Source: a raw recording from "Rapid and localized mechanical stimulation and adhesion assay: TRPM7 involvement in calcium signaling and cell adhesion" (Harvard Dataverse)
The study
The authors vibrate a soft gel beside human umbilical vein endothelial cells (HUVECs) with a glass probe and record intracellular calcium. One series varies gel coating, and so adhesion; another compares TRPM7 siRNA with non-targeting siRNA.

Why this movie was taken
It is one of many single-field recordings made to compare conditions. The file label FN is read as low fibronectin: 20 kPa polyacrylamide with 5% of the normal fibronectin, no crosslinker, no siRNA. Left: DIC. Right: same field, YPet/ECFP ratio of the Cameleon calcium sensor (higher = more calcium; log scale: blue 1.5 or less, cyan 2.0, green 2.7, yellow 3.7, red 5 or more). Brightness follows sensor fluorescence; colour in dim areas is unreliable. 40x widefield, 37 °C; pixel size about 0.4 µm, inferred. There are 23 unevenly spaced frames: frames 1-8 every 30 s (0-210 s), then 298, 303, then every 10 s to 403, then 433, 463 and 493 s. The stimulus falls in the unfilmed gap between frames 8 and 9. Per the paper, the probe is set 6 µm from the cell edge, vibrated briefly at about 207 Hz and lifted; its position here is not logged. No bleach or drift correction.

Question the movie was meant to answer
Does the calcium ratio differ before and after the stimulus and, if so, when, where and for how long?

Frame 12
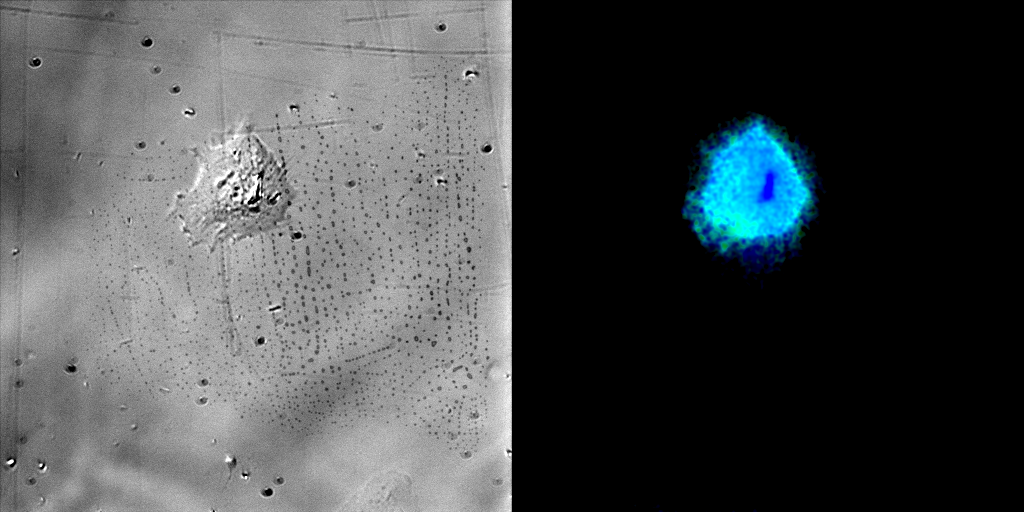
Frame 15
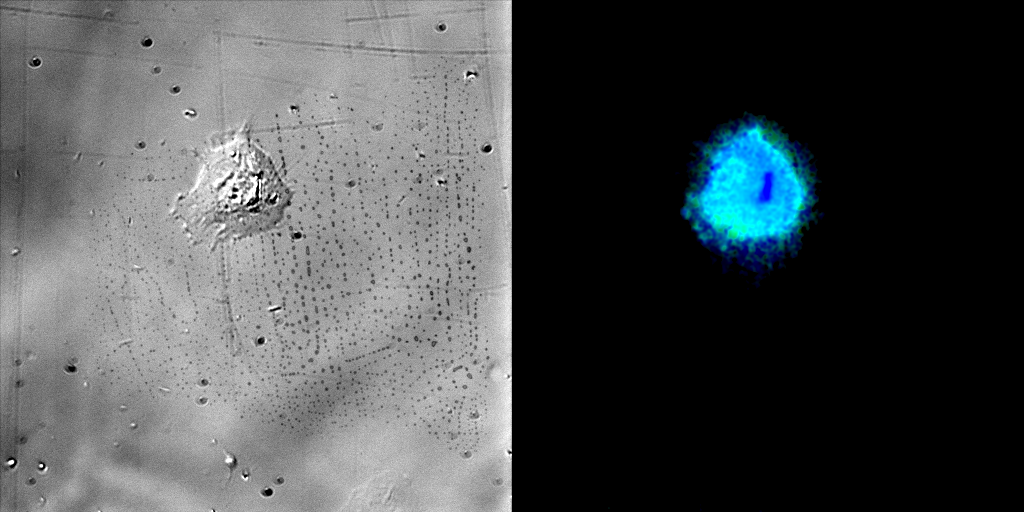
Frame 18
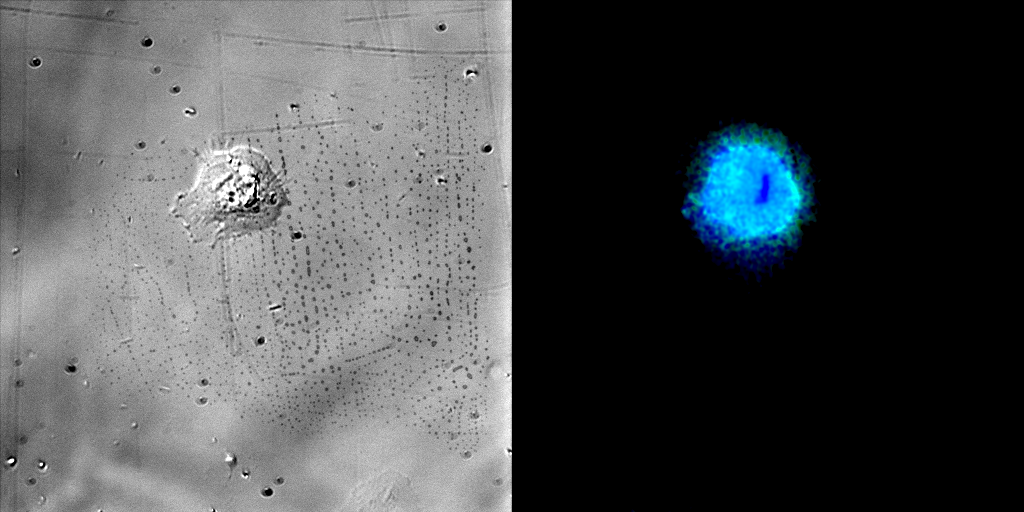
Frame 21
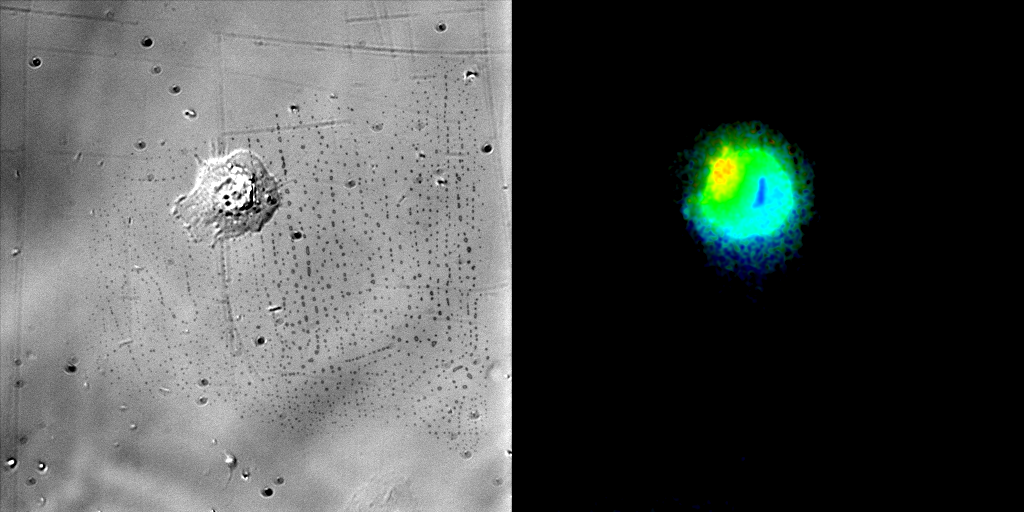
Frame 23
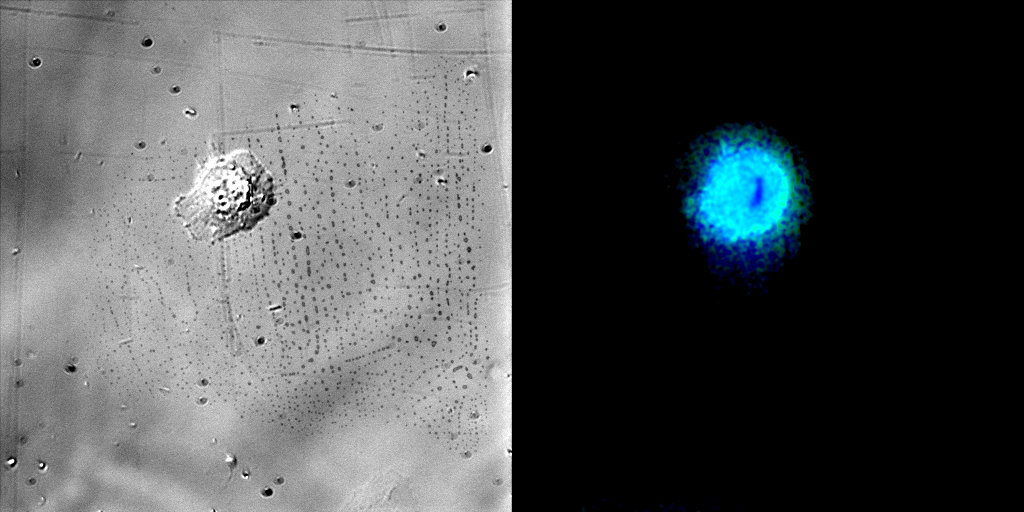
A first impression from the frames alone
A delayed second calcium rise, larger and wider than the first recorded one, starts from a different flank with no recorded second stimulus. Frames: the Cameleon ratio is about 1.8-1.9 at 403 s (frame 20), about 4 at the focus at 433 s (frame 21), and just above 2 by 463 s. The ratio grades away from the focus, and even the far side exceeds 2. The first rise was centred on the other side of the anchored corner and left the far end at baseline. The second focus lies on the flank facing the tip that detached about 60 s earlier. Knowledge: endothelial calcium events can come from channel entry, from IP3-driven release, or arise spontaneously. Inference: losing the tip may have moved load onto the remaining tethers and opened stretch-sensitive channels there, or stores may have become excitable after the first response. A spontaneous event is also possible. The true first peak was not filmed, so 'larger' applies only to the recorded frames.

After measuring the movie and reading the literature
Second calcium burst elsewhere in a prodded cell
In two of six cells filmed around a brief vibration, a second calcium burst appeared on another flank about two to two and a half minutes after filming resumed; one of the two lost a tip shortly before and the other showed no visible loss of attachment, and what causes the burst was not tested.

What caused this second rise could not be tested. There are no sham-stimulated cells, blockers, force measurements or fast frames in the movies I could examine. What can be said is that it is real, and that something like it occurred in 2 of 6 recordings.

In the upper-left part of the cell the Cameleon ratio was 1.93 at 403 s, 3.81 at 433 s and 2.08 at 463 s. Half of the cell core exceeded 1.3 times baseline, whereas no baseline pixel exceeded 1.12 times. The first recorded rise reached 1.66 times and covered 18.5% of the core. The two foci lie about 107 degrees apart, but overlap at the left corner, and the right side had not fully recovered by the end. Drift, repeated frames and scale saturation do not explain it, and no probe-like object or brightness step accompanies it. Smoothing and colour rendering prevent a separate donor and acceptor check, but would not produce so broad and short-lived a change. One frame samples the event, so the brightest flank need not be where it began, and true peaks cannot be compared.

The first reader linked the event to a lost tip. The tip pulls in mostly between 363 and 373 s, 30-70 s earlier, and the neighbouring edge was retracting. That order fits a transfer of load but does not demonstrate it. The focus is not at the tip, and the cell was rounding throughout.

In FN-D1-C5, filmed on another day, the first rise was at the bottom and a second (1.80 to 3.03, then 1.85) appeared at the top 158 s after imaging resumed. I saw no detachment there, though small losses could escape DIC at 30 s intervals, and this cell also had a small left-edge rise at 307 s. Four other movies showed no clear late event; one had only 105 s of follow-up, one had no first response, and one had a weak rise in a dim area in its last frame.

I favour a cell-generated transient that does not need tip loss, at about 60%. Whether vibration provoked it is open: none in 862 s of pooled baseline and two in 1041 s afterwards is a split expected by chance 30% of the time.

The source passages I read describe a transient rise near the probe that re-stabilizes. The nearest paper, from the same laboratory, describes local and global first responses in this assay. Repeated force-evoked oscillations are known in mesenchymal stem cells, and traction-evoked Piezo1 flickers in other cells. What is left as new is a late rise on another flank in two cells.

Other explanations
1. Load transfer after tip loss opens stretch-sensitive channels: about 20%. For: tip loss 30-70 s before; focus on the flank with retraction strands; that edge was pulling in (radius at 135 degrees 54.5 px at frame 17, 47 at 20, 45.5 at 21; at 150 degrees 52.5, 51, 49.5); myosin traction evokes Piezo1 flickers elsewhere. A one-frame rise sits at the retracting edge at 373 s (1.86 to 2.24), though edge motion between channel exposures could give it. Against: 1 of the 2 cells showed no visible detachment; no large rise in the 30 s after tip loss; shrinkage throughout makes some prior detachment likely by chance. Force not measured. Edge radii come from brightness and are affected by fading; DIC confirms the tip loss.
2. Deterioration or rounding: about 15%. For: bright-mask area falls from 12,128 to 8,102 px (partly fading), DIC shows rounding, recovery is incomplete. Against: focus returns to 1.96; FN-D1-C5 kept its area (26,775 to 26,152 px).
3. Unlogged second stimulus: about 5%. Against: plain 30 s logged cadence, whereas the logged stimulus pauses took 88-143 s in the movies opened; no DIC step.
4. Optical or rendering artefact: under 1%.

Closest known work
Nearest: PMC3203865 (opened, passages): same laboratory, HUVEC, Cameleon, gel vibration; local or global first responses, entry trigger, ER/PLC spread. Left as new: a late rise from another flank, in 2 of 6 recordings.
PMC4337650 (opened, passages): laser-tweezer traction gives repeated oscillations in mesenchymal stem cells, 11 of 20 control cells, 1 of 21 with TRPM7 siRNA. Differs: cell type, sustained traction; no switch of site in the passages read.
PMC6685976 (opened, passages): traction evokes local Piezo1 flickers without external force. Differs: small TIRF signals, not cell-wide.
PMC4421034 (review, opened, passages): local pulses, stretch-opened TRP channels, rear influx aiding detachment; its reference list includes repetitive histamine spikes in human endothelial cells.
PMC4422584 (opened): source; no second rise in the passages read.

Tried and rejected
Drift, duplicate frames, scale saturation and baseline noise: rejected. Visible second probe or DIC step: not seen. Tip loss as a requirement: weakened, not excluded, by one cell. The edge rise at 373 s as evidence of detachment-evoked calcium: not relied on.
Processing: the movie is a widefield ratio, smoothed and rendered in colour, with brightness mostly saturated, so donor and acceptor cannot be checked separately; channel misregistration could create edge colour but not a graded change over half the core that disappears at the next frame. Widefield cannot say at what height the signal starts. Sparse frames can hide the onset, so the brightest flank at frame 21 need not be the starting point.
Searches for endothelial spontaneous transients and caveolar initiation sites gave no closer match.

